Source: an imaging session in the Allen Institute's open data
# Deep in mouse visual cortex, each kind of scene has its own active cells

Half a millimetre below the surface of one mouse's primary visual cortex, the total activity of the excitatory cells said little about which stimulus was on the screen. While the mouse ran, their signals stood clear of the noise 9–14% of the time, whether it watched gratings, flashing spots, photographs or a film. On a blank grey screen the figure was 8%.

What changed was which cells were active. Each kind of stimulus engaged its own minority, held it for minutes, and called up the same minority when it returned as much as 45 minutes later. Even the grey screen had its cells, and every stimulus but a small grating patch turned them down. The animal added a second surprise. With no task and no reward, it tended to speed up and stop at the same moments of a repeating film.

## The cells and the experiment

The recording covers six planes, 434 to 514 micrometres deep. This is probably upper layer 5, perhaps with the bottom of layer 4. From other work, layer 5 pyramidal cells gather input from across the cortical column and send its output to other cortical areas, the striatum, the thalamus and the midbrain. The label used here marks excitatory cells without telling these projection types apart.

The mouse was a four-month-old male, head-fixed and free to run. Its cells carried the slow calcium indicator GCaMP6s and were imaged six times a second for an hour. Bright cells showed up in several planes, so 532 outlines amounted to about 298 distinct cells. The glow of the surrounding axons and dendrites, called neuropil, is strong at this depth and was subtracted. Activity is given in standard units: one unit is one standard deviation of a cell's own signal over the hour, counted from its resting level.

Five kinds of stimulus each came in two blocks. They were full-screen drifting gratings, the same gratings in a 30-degree patch, sparse black and white spots flashed on grey, rapidly changing photographs, and a 30-second film shown 15 times per block. Gratings lasted two seconds, with one second of grey between them. One photograph block used 12 pictures and the other 118. There were also five minutes of plain grey. The mouse ran for 59% of the session, typically at 43 cm/s, and covered about 840 metres. Because it both ran and rested during most kinds of stimulus, the effects of seeing and of moving can largely be separated.

## Five kinds of stimulus, five sets of cells

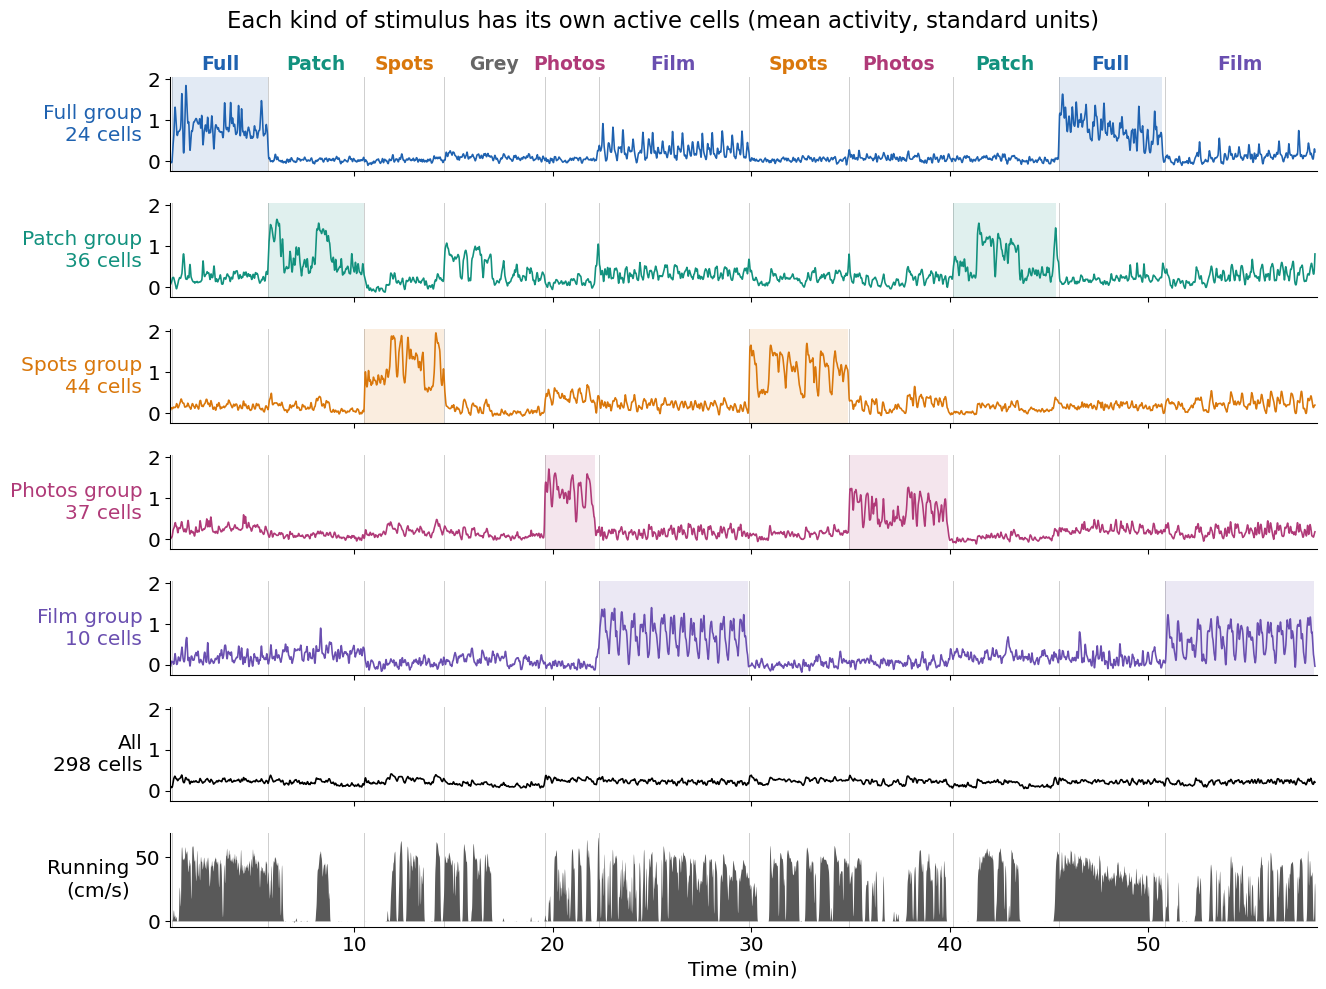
About half of the cells, 151, averaged more than 0.6 units during running in the first block of at least one kind of stimulus. The figure groups them by the kind they favoured: 24 for full-screen gratings, 36 for the patch, 44 for spots, 37 for photographs and 10 for the film. The second shaded block in each row is therefore an independent test, and in it 82% of these cells kept their favourite. Each group averaged 0.8–1.3 units during its own stimulus and no more than 0.4 during the other four. Meanwhile the whole population stayed between 0.21 and 0.32 units during running in all ten blocks. A lighter neuropil correction widens that range to about twofold and leaves the grey screen well below it.

The pattern of activity across all cells correlated at 0.71–0.95 between two blocks of the same kind, and at only 0.10 on average between different kinds. These comparisons use running periods alone, so locomotion does not explain them. Slow drift does not either, since matching blocks lay 15 to 45 minutes apart with other stimuli in between. The groups were intermingled, with no detectable clustering across the field or in depth.

They are not exclusive cell types. Of the 30 most active cells in one block, 72% were among the top 30 in the matching block and 16% in a block of another kind, where chance would give 10%. Each stimulus seems to make a largely independent draw from the same pool. The film group is also misleadingly small. The film drove most cells, but typically for only about 3 of its 30 seconds.

The spot cells are the most striking group. Spots covered just 5% of the screen, yet these cells switched on within two seconds and stayed active through blocks of four and five minutes. They included 24 of the only 30 cells whose receptive fields could be mapped. Receptive fields measured with spots thus describe a special tenth of this population.

A probable mechanism is selective excitation combined with shared inhibition. On this view, cells differ in the size, speed and abruptness of the change that drives them, and the best-driven cells recruit interneurons that hold down the rest. Electron microscopy shows that thick-tufted layer 5 cells connect locally mainly to inhibitory cells that connect back to them (Bodor and colleagues, 2025). Such wiring could keep the total steady, but no inhibitory cells were recorded here.

## The grey screen has cells of its own

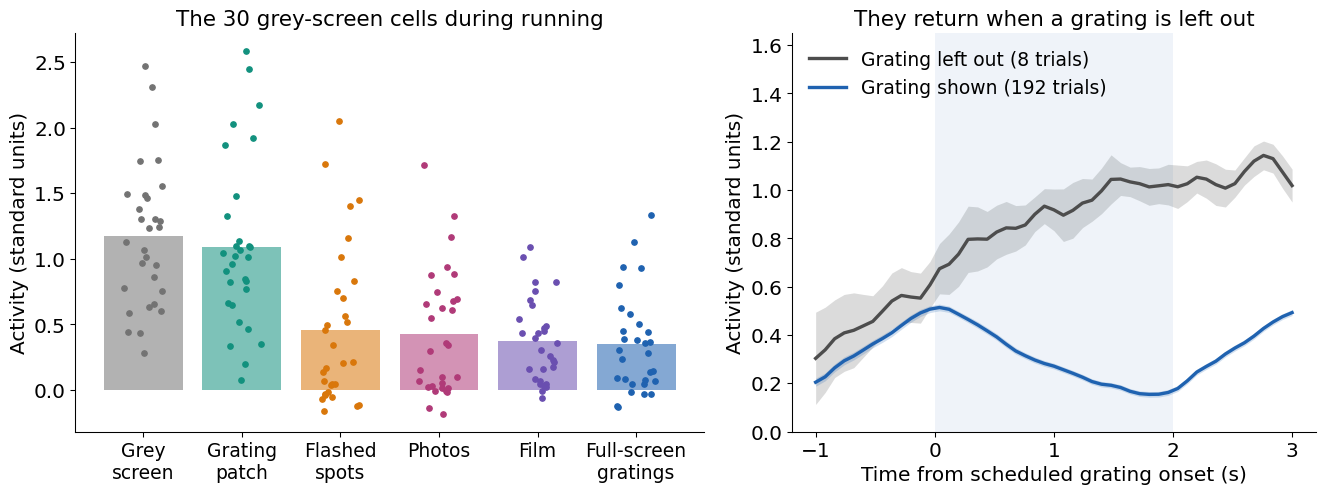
The mouse ran in front of the grey screen for just under two minutes. The 30 cells most active in one part of that time averaged 1.17 units in a separate part. That is as much as the stimulus groups reached with their favourite stimuli. They needed running, and fell to 0.25 units when the mouse stood still.

They also needed a nearly empty screen. With the mouse still running, their activity dropped to 30% during full-screen gratings, 32% during the film, 36% during photographs and 39% during spots. The drop persisted at matched pupil size, but its size depends on the neuropil correction. With no correction at all it was still about half for gratings and film, but only 13–21% for photographs and spots.

Eight trials in which a grating was left out give a more direct test. The grey-screen cells climbed to 1.02 units, against 0.27 on ordinary trials, and all eight trials showed the rise. They began to recover in the ordinary one-second gaps between gratings too, so the rise looks like release from suppression and need not signal a broken expectation.

The grating patch, which leaves most of the screen grey, spared them: they kept 93% of their activity. Twenty of them belong to the patch group above, and none of the 30 was tuned to the patch's grating. Across all cells, the patterns for grey and for the patch correlated at about 0.7. Much of the patch group is really a grey-screen group.

Other work describes a rhythm passed from the visual thalamus to the cortex that grows with light and running and shrinks with contrast (Saleem and colleagues, 2017). The grey-screen cells share its dependence on running and contrast. That they inherit this thalamic drive is a guess, and local inhibition from stimulus-driven cells would serve as well.

These five minutes of grey showed little sign of replaying visual responses. The strongest shared fluctuation followed running (correlation 0.89). With running and pupil size accounted for, correlations among the most active third of cells averaged only 0.007, because positive and negative ones cancelled: 8% of pairs lay beyond ±0.2, against 0.4% by chance. How strongly a pair fluctuated together bore almost no relation to how alike its film responses were (0.02) or its grating tuning was (0.04). It did predict how the pair varied together from one film showing to the next (0.23, against a chance limit of 0.04). What spontaneous and evoked activity share here is mainly their variability, probably through common inputs unrelated to the picture.

## Running boosts the engaged cells and swaps others out

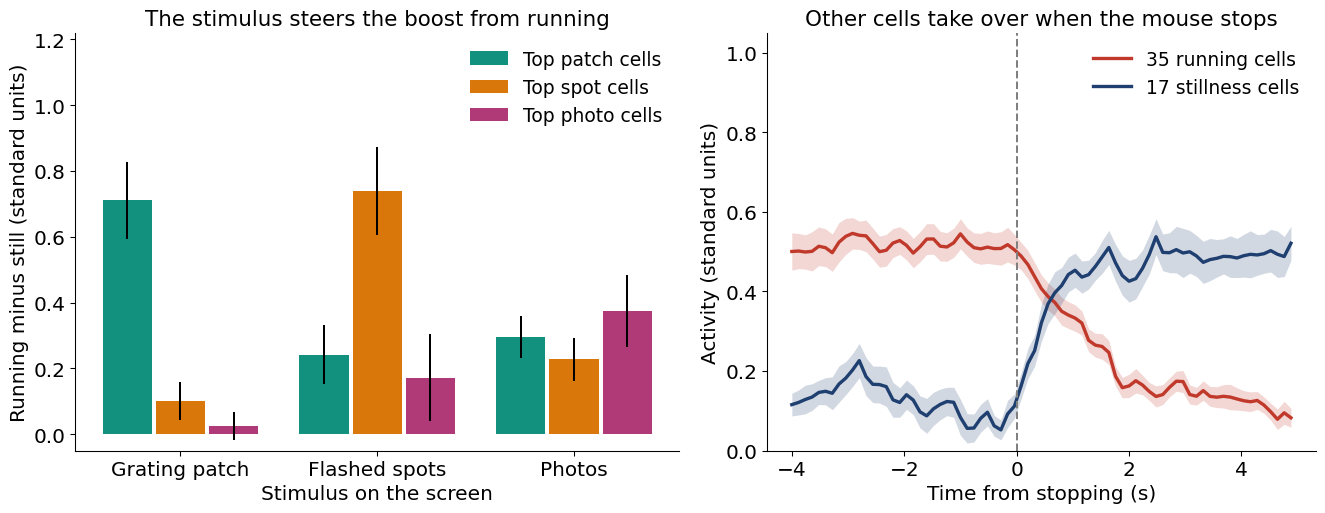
Running raised mean activity 1.3- to 1.9-fold in most blocks. It made no difference in the first film block, and the mouse rested too little during full-screen gratings to tell. The stimulus steered where the extra activity went. The 30 cells most active during running in the first spot block gained 0.74 units from running in the second. The same cells gained only 0.10 during the patch and 0.23 during photographs. Spot cells picked with equal weight on running and rest gained less, 0.51 against 0.08 and 0.16, but in the same order. The top patch cells gained 0.71 with their own stimulus and under 0.3 with the others. The top photograph cells leaned the same way, though less clearly. In upper layers, too, the effect of running is known to depend on visual context (Pakan and colleagues, 2016).

This resembles a turned-up gain, but it was not a uniform one. The cells most active during stillness gained just 11–37% when the mouse ran. Some cells also kept a fixed allegiance to one state. On the grey screen, 35 cells clearly followed running and 17 clearly followed stillness. During visual stimulation, 34 of the 35 and 16 of the 17 kept their preference.

The stillness cells were more than three times as active at rest as during running, although without the neuropil correction only about half of them dimmed when the mouse ran. Across 32 stops they rose within a second after the mouse halted, while the running cells faded over about two seconds. They followed the stop and did not anticipate it. Movement of the brain through the focal plane is an unlikely cause, because copies of the same cell in other planes changed in the same direction in 63 of 67 cases.

The likely mechanism is a widespread arousal or movement signal that pushes cells already near threshold into strong firing, while added inhibition quiets others. The pupil widened whenever the mouse ran, so this session cannot separate arousal from locomotion itself.

## Large gratings recruited far more cells than a patch

Many cells in mouse visual cortex respond less as a grating grows beyond their receptive field. This population leaned the other way. Full-screen gratings revealed tuning for direction or stripe width in 133 cells, or 45%. The patch did so in 13 cells, or 4%. Among the tuned cells excited by full-screen gratings, 44% responded at least three times as strongly to their best direction as to its opposite.

Behaviour probably exaggerates this gap. The mouse ran through 92% and 95% of the two full-screen blocks, but only 27% and 37% of the patch blocks. With 62 running trials of each, at nearly equal speeds, about 40 cells were tuned to the direction of the full screen and 11 to that of the patch. On those matched trials the population identified the full screen's direction 78% of the time and the patch's 24% of the time, against 8% by chance. The few patch cells were informative, however: the best ten alone reached 44%.

Running is known to weaken suppression from the surround (Ayaz and colleagues, 2013), and deep cells may pool input over a wide area. Both would favour large gratings. A duller cause probably contributes as well: the typical receptive field lay an estimated 12–16 degrees from the centre of the patch, near its edge. Eleven of the 13 patch-tuned cells sat in the half of the field that the patch drove best. Even that half held 61 cells tuned to the full screen. The session shows broad recruitment by large gratings, but it cannot show that these cells lack surround suppression.

## The film paces the mouse

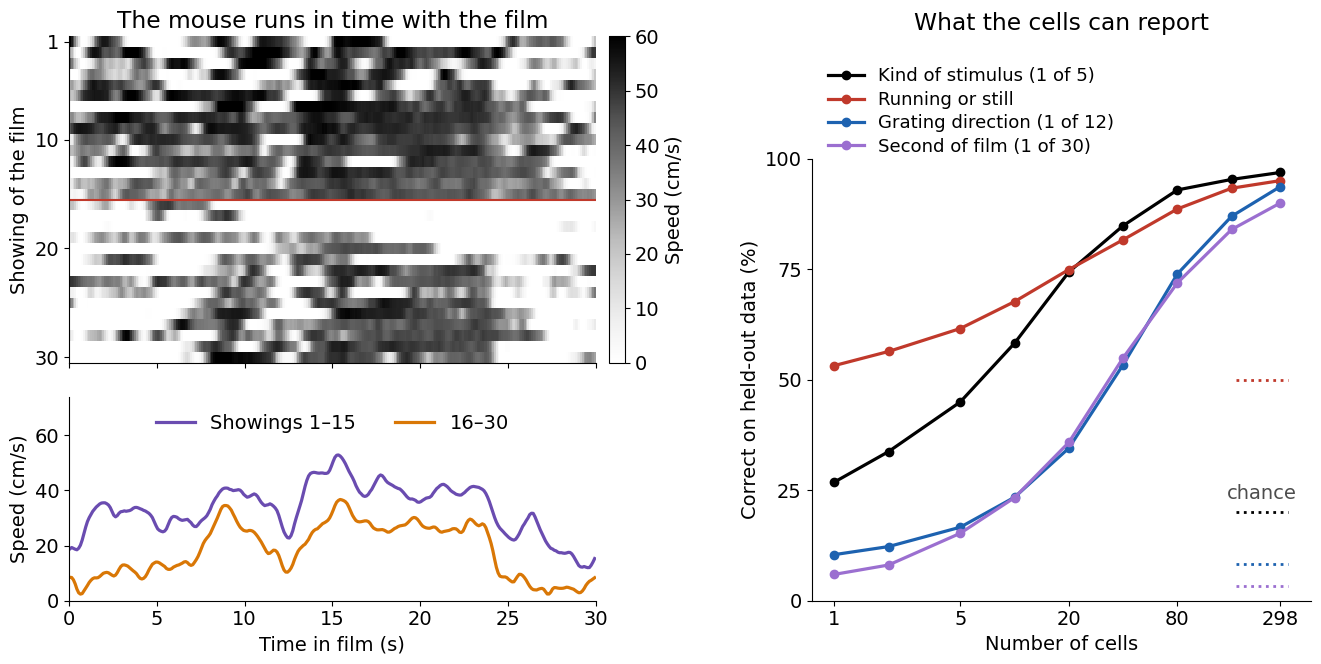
The mouse's running was locked to the film. About 15 seconds in, it was running 90% of the time and averaged 41 cm/s. In the closing seconds it was running 38% of the time and averaged 10 cm/s. The difference had this sign in 28 of 30 showings. Time in the film explained 18% of the variance in speed, whereas randomly shifted showings typically gave 2% and never more than 9%. The speed profile returned after a 21-minute break, with a correlation of 0.87, down to a brief hesitation near 12 seconds.

Gratings moved the mouse too. Within a second of a full-screen grating vanishing, it slowed from 44 cm/s by an average of 9 cm/s, and it slowed on 88% of running trials. It did not need motion to pick up again: on the eight trials when the next grating was left out, it recovered from 31 to 41 cm/s in front of plain grey. One guess is that an abrupt change of scene triggers brief braking. The film's pictures were not available to test this, and nothing here shows that the recorded cells cause the behaviour.

Such locking can make a movement signal pass for a sensory one. Responses to sound in visual cortex, for example, can be predicted from the movements that the sounds evoke (Bimbard and colleagues, 2023). Here 249 cells, or 84%, followed the film reliably, and 25 cells had film profiles that closely resembled the running profile or its inverse.

For the population, though, the response was mostly visual. Just as many cells followed the film once speed and pupil size were accounted for. Speed and pupil alone identified the current second of the film about 10% of the time, whereas the cells did so 89% of the time. In the second block they were right on 96% of running seconds and still on 78% of stationary ones. The detailed sequence probably comes from each cell's preferred features passing through its receptive field, with running adjusting its strength.

## Responses fade in seconds but last the hour

The neuropil response to a full-screen grating peaked at half a second and lost about 60% of its size before the two-second grating ended. Tuned cells viewing their best grating held their fluorescence level from one second onward. Because the indicator is slow, that plateau probably hides a decline: their estimated firing fell to about a third of its peak by 1.5 seconds. Depressing synapses and delayed inhibition are the usual explanations.

Slower changes were small. Responses to the best grating were 9% weaker in the last four presentations than in the first four, and the mouse's slower running late in the session could account for that. The cells did not tire of the film. Their mean level sank 19% across the first 15 showings, along with the neuropil, but their rises and falls with the film kept their size to within 5%. In the second film block the responses grew, as the mouse went from resting to running.

The code for the film barely drifted. A readout fitted to the first block was 94% correct on other showings from that block and 90% correct on showings more than 20 minutes later. The code for grating direction held somewhat less well, at 85% within a block and 73% between blocks 45 minutes apart.

## A few dozen cells give the kind of scene, a hundred or more the details

The right-hand panel of the last figure shows what randomly chosen cells could report about data held out from the fit. Three seconds of activity identified which of the five kinds of stimulus was playing 74% of the time with 20 cells, 85% with 40 and 97% with all 298. One second of activity told running from stillness 89% of the time with 80 cells and 95% with all.

Details took about four times as many cells. The second of the film, one of 30, was identified 55% of the time with 40 cells and 72% with 80. The direction of a full-screen grating, one of 12, reached 74% with 80 cells and 94% with all, when the readout learned from both blocks. These questions have more possible answers and were asked of shorter stretches of activity. Another probable reason is that a cell signals the kind of scene through much of a block, but signals a given frame or direction only occasionally. Deep imaging is noisy, so neurons receiving the actual spikes may need fewer cells.

These results come from one hour in one very active mouse, and cells too quiet to be seen are missing from every fraction. Within those limits, a target that merely summed this population would learn little. The sum told running from stillness 72% of the time, against 50% by chance, and gave the kind of stimulus 28% of the time, against 20%. A target that listened to a few dozen particular cells could learn both far better. Whether the different sets of cells project to different targets remains open.

